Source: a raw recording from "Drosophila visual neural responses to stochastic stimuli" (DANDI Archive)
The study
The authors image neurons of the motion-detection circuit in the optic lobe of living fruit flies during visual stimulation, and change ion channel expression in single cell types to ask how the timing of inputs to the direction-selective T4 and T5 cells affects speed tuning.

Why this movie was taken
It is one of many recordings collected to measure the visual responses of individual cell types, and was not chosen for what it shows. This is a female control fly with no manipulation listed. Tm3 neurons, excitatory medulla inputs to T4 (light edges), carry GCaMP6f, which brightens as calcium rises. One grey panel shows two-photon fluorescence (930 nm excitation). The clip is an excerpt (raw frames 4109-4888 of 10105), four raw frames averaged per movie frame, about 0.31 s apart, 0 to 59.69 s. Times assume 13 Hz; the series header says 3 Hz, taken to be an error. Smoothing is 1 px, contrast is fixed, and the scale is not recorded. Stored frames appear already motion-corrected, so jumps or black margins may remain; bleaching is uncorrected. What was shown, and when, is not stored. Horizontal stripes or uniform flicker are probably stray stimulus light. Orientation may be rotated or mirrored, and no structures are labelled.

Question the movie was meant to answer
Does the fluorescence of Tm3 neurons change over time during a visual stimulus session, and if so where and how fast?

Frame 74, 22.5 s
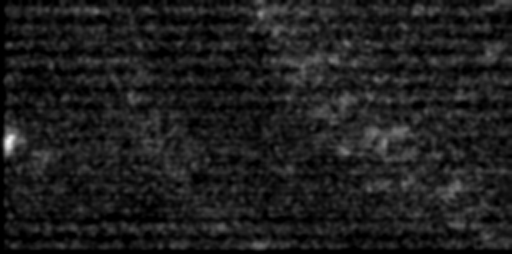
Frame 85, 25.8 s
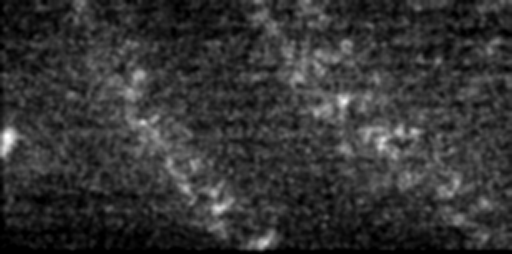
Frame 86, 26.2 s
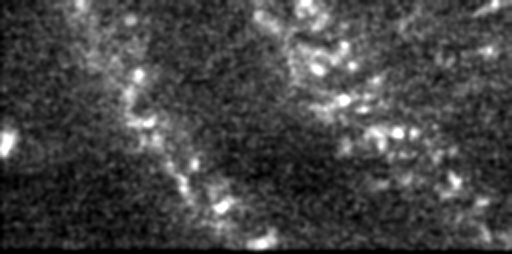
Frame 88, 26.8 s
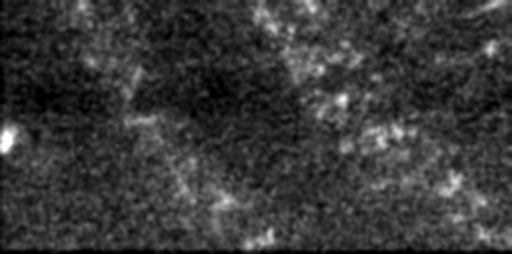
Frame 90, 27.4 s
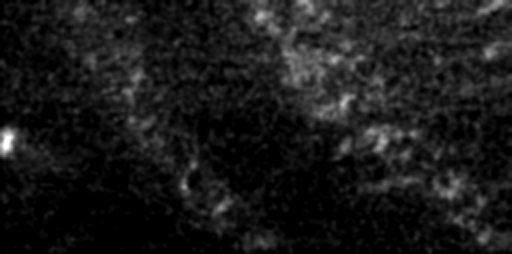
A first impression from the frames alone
Two Tm3 arbor bands decay differently under the same drive. Seen: both bands peak at 26.2 s. By 26.8 s the sparser band holds less than half of its peak gain, and by 28.9 s it is a faint line, while the denser band's clusters stay distinct to about 30.5 s. Known: Tm3 has dendrites in M1 and M5, and in other work the GABA contribution to its response is strongest in M1. Inference: if both bands belong to the same cells, local inhibition, calcium channels or calcium clearance differs between layers, so one neuron would carry a transient and a more sustained calcium signal. A second recording from this fly reportedly lacked the difference. Plane, neurite density or stimulus content may therefore explain it.

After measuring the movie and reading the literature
One Tm3 arbor layer fades faster than another
In one of six recordings the outer layer of branches of Tm3 visual neurons flashed and then faded much more than a deeper layer in all six response cycles, but both layers may be reporting one shared signal with different compression, and a second recording from the same fly did not show the difference.

The tests that would establish layer-specific kinetics within a cell could not be run: single-cell labelling, a calcium-insensitive red marker, a known stimulus and a GABA-receptor block. The replication test that could be run went mostly against the strong claim: it appears in 1 of 6 recordings, and a second recording of the same fly lacks it.

Within that recording the observation is solid. The sparse band lies nearer the cell bodies and the dense band sends neurites deeper, so M1 and M5 are reasonable but inferred names. In six of six cycles the sparse band loses more of its onset gain: mean late/early 0.32 against 0.62. All segments agree, as do beads (0.33, n=18; 0.60, n=30).

Could data handling have made it? Four-frame averaging treats both bands alike and may blunt the peak, but does not explain a threefold fall in one band over seconds. The gap subtraction is not the cause, nor is black-level clipping. The excerpt shows only six cycles of unknown stimulus, so it may have selected a stretch where the difference is large. Lateral movement is unlikely; axial movement is not fully excluded.

The cause is untested. Relative to resting brightness the plateaus are equal (0.55 and 0.59), and the sparse band instead has a twofold larger onset transient. A static compressive map predicts 83% of dense-band variance in held-out cycles with small phase residuals. One shared adapting drive, compressed more in one layer, would therefore look like two decay rates.

Several measurements speak against that simple account. At matched dense-band level the sparse band is still higher early (168) than late (126). Beads matched for onset dF/F0 still differ between layers, though overlap is small. The dense band lags at onset and misses brief offset transients. Two other control flies show a milder difference, 5/5 and 6/6 cycles, and a lag; the remaining three recordings do not. In the main movie, axon pieces and soma are more sustained still.

The source paper could not be opened. The nearest paper opened, PMC6845231, recorded Tm3 calcium in M1, M5 and M9/10, separated peak from plateau, and found the Rdl effect strongest in M1; its supplementary traces probably allow this comparison. What is left is the simultaneous comparison in one plane, in one recording.

Verdict: real in this movie; layer-specific kinetics only partly supported, and no claim about Tm3 in general follows.

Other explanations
(1) Layer-specific dynamics within Tm3: about 33%. For: matched beads still differ; late/early rises from 0.28 (outer) to 0.61 (dense), 0.88-1.05 (axon pieces) and 1.01 (soma) in this movie; dense band lags in 3 of 6 recordings (asymmetry 0.09-0.13), and in two of these past frames improve the fit (0.891 to 0.916; 0.866 to 0.903). Against: no lag in 3 of 6, including the same fly (-0.019); static map suffices for most of this movie. (2) Other cell types in the outer band, or different visual-field positions: about 12%. Driver specificity and retinotopy not recorded; uniformity along both bands (6/6 segments) speaks against position. (3) Axial focus shift, stimulus light or processing: about 5%. Early-late bead pattern correlation 0.89 and 0.92; three backgrounds and a clipping test agree. The decisive focus test, a red marker, cannot be run on these data.

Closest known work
Nearest: PMC6845231 (opened). GCaMP6f in Tm3 and Mi1 by layer (M1, M5, M9/10) to 5 s full-field flashes; transient decaying to plateau within 2 s described for Mi1; peak and plateau quantified; Rdl rescue of Tm3 strongest in M1, Rdl mainly rescuing plateau and GluCl-alpha peak. Same: cell, indicator, layers, peak-plateau form. Different: passages read do not compare M1 with M5 decay. Captions of Figure 2-figure supplement 2 and Figure 4-figure supplement 1 suggest layer traces are plotted; not viewable here. Left as possibly new: the simultaneous within-plane comparison and its near-static relation, in one recording. Its plateau result does not predict a weaker M1 plateau. PMC13211874 (opened): C2/C3, larger amplitude in M1, similar kinetics across layers; other cell types. PMC7655108 (opened): channel localisation within T4/T5; a mechanism lead only. PMC6664352 (not opened; search result): review of calcium signals by compartment.

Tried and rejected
Stimulus bleed-through (three backgrounds); saturation and black-level clipping; lateral drift; a few beads driving the result; resting brightness alone (within-band correlation with F0 -0.34 and 0.17); linear low-pass of the sparse band (best r 0.887, no better than static power 0.6, r 0.90). Not decided: gap neurites too dim to classify (F0 9-17; ratios 1.06 and 0.42).

